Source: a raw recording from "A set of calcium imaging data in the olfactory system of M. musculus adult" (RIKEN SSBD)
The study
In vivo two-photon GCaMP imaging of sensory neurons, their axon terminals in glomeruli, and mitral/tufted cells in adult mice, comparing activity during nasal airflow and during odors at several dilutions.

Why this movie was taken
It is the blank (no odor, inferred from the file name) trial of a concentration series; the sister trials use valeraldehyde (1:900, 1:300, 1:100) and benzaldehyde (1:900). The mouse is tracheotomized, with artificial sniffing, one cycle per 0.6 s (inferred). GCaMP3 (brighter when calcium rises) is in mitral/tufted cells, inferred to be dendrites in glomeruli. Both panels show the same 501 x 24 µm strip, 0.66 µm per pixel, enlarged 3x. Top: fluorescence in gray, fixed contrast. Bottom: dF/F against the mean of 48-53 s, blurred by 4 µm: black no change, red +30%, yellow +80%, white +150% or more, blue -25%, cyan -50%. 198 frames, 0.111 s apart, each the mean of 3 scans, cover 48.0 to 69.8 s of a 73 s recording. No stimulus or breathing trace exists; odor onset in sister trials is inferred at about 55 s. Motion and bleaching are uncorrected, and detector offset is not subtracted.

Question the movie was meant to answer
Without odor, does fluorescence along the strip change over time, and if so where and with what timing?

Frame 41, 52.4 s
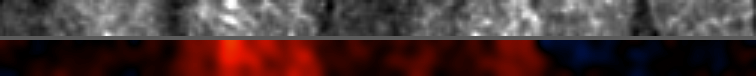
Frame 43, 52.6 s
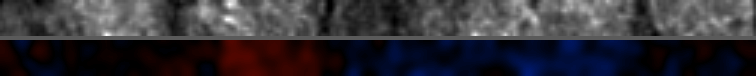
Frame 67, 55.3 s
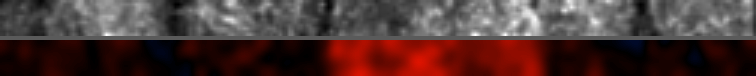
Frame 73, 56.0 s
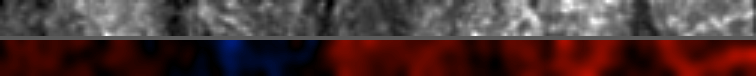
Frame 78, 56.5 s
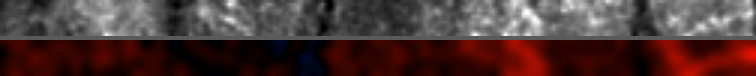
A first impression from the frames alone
Bursts of one glomerulus seem to use different dendrites at different times. Seen: at 52.3-52.4 s and 63.8 s one narrow patch in the first-gap half of the tuft dominates, and dendrites nearest the first gap rise only about half as much. At 57.1 s and 69.1 s the patch is not dominant: its upper part is weaker than the flanks, the strongest rise lies further toward the second gap, and at 69.1 s the first-gap side joins more fully. At 67.9 s the patch is low while the rest is near baseline. The notes treat the tuft as one unit. Inference: separate mitral, tufted or external tufted cells within the glomerulus may be recruited in different combinations, so that uneven participation is variable and not a fixed property of the patch. In established work, sister cells share input but can differ in timing and gain. A small focus change late in the movie could also demote the patch.

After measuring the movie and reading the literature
One glomerulus's bursts vary slightly in pattern
Without any odor, a patch of olfactory nerve-cell dendrites flares mostly as a unit, but in 4 of 8 flares the share taken by its parts differs from the others by more than noise or measured movement explains; whether the parts are different cells is untested.

No cell is resolved here and the source paper could not be read, so 'different dendrites' is untested at the level of cells. What is seen is smaller: in one mouse, one tuft, 4 of 8 odor-free bursts differ in internal pattern from the other seven. Only one, at 69.1 s, differs within the half of the tuft that holds the patch.

The tuft bursts mostly as a unit; zones correlate 0.90-0.97. At 52.4 and 63.8 s the patch leads and the first-gap side rises about half as much. At 69.1 s the patch drops below its expected share, a spot farther toward the second gap leads and the first-gap side joins (z = -4.5, +6.0, +4.0). At 62.0 s the balance moves between halves. The reader's 57.1 s example is partly a strip-wide rise and the 67.9 s dip is ordinary. The windows were chosen after viewing, and larger patch departures occur elsewhere, so the variation is continuous, not a property of bursts.

A fixed map with noise and tripled lateral motion gives chi2 up to 131 against the measured 241, and an artificial halving of the patch is detected in 20 of 20 runs. Textures at early and late bursts correlate 0.96. Regression of sniff rhythm, neighbors and indicator lag leaves a coherent component but shrinks the patch deviations to -3.3 and -2.4. Averaging and blur are the same for every frame and cannot change a fixed map; a single plane can, however, mix in another structure.

Before odor, sub-tuft variation exceeds its null in 5 of 5 movies, the control region in 1 of 5. During odor the control fails in all four odor trials, so those periods count little. Four of five other regions of the blank also exceed their null, and the specific maps do not clearly recur.

Several mitral or tufted cells sharing most of their drive is the simplest biology, by inference (about 55%). Two overlapping glomeruli are a serious rival (about 30%): the strongest component splits the tuft in half, although sniff phase is equal across it. Axial movement was not measured directly.

The nearest opened paper, PMC6597857, shows sister tufted cells of one mouse glomerulus differing in timing under artificial inhalation. What is left as new is a burst-to-burst change without odor, in one tuft. Sparse labeling would decide.

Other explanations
1. Two abutting or overlapping glomeruli, or out-of-focus dendrites or a labeled soma from elsewhere (about 30%, raised after). For: the strongest component splits the tuft into halves, and within the patch's own half only 1 of 8 bursts deviates. Against: zones correlate 0.90-0.97, sniff phase is equal within about 6 degrees in all blocks, imaged neighbors were regressed out, and 69.1 s deviates within one half. Unimaged depths are not excluded.
2. Calcium kinetics, indicator nonlinearity or local dendritic calcium in one set of cells (about 10%). Against: lags and powers regressed. For: only simple forms modeled.
3. Motion or focus (about 5%). Against: block shifts at most 0.1 µm, burst textures 52.4 vs 69.1 s correlate 0.96, late blocks 0.98-0.99 with the mean, simulation with tripled lateral motion fails to reproduce it, one bright static region at the null. For: 4 of 5 other blank regions also exceed the 95% null (one, x 345-447, barely: 1.28 vs 1.15), and the static region exceeds it in odor trials. These regions are active or span borders, so they are not clean controls. Axial motion was not measured directly.
4. Shot noise alone: rejected for the total effect (interleaved frames calibrated at 14.0); it suffices for the 67.9 s claim, and with background for the 57.1 s claim.
5. Sniff-locked map mixed with a burst map: the sniff map is also patch-dominant (1.47 in the upper patch block) and sniff terms were removed.

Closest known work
Nearest opened: PMC6597857 (passages read). Mouse, artificial inhalation, two-photon; sister superficial tufted cells of one glomerulus differ in inhalation-linked onset and time to peak. Same: diversity among cells of one glomerulus under controlled airflow. Left as new here: burst-to-burst change of sub-tuft pattern without odor, in one tuft (4 of 8 bursts), with cell identity untested.
- PMC5890244 (passages read): sister M/T cells of the M72 glomerulus respond diversely to most ligands in awake mice. Differs: spikes, odors, mostly different animals.
- PMC8270923 (passages read): Xenopus larvae; says correlated spontaneous calcium activity throughout mitral dendrites has been used to separate mitral cells. Closest idea; the postsynaptic work is cited there and was not opened.
- PMC8059884 (passages read): glutamate and calcium in M/T tufts of a glomerulus match closely, treated as one unit.
- PMC6175855 (passages read): mitral recruitment differs with input strength; no spontaneous tuft maps.
- PMC13116878 (passages read): basal activity differs between glomeruli, not within one.

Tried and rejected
- Absolute (not locally referenced) burst maps, chi2 492: inflated by background, not used as main evidence.
- 57.1 and 67.9 s claims: not supported.
- Cross-trial matching of maps: inconclusive.
- Whole-trial odor movies as replication: controls fail in 4 of 4.
- Gray saturation: 0.03% of tuft pixels.
- Non-negative factorization was not run; lagged covariance was used because white noise drops out.
- Patch/rest mean ratios in low-signal windows ignored, denominator near zero.
- Could processing have produced it? Frames average 3 scans of one plane, the color panel is blurred by 4 µm, and only 48-69.8 s of 73 s is shown. A fixed linear average or blur cannot make a fixed map change between bursts. The baseline includes the 52.4 s burst but is the same for every frame. Depth mixing in a single plane and a 22 s excerpt do limit the claim: an overlapping structure could produce it.

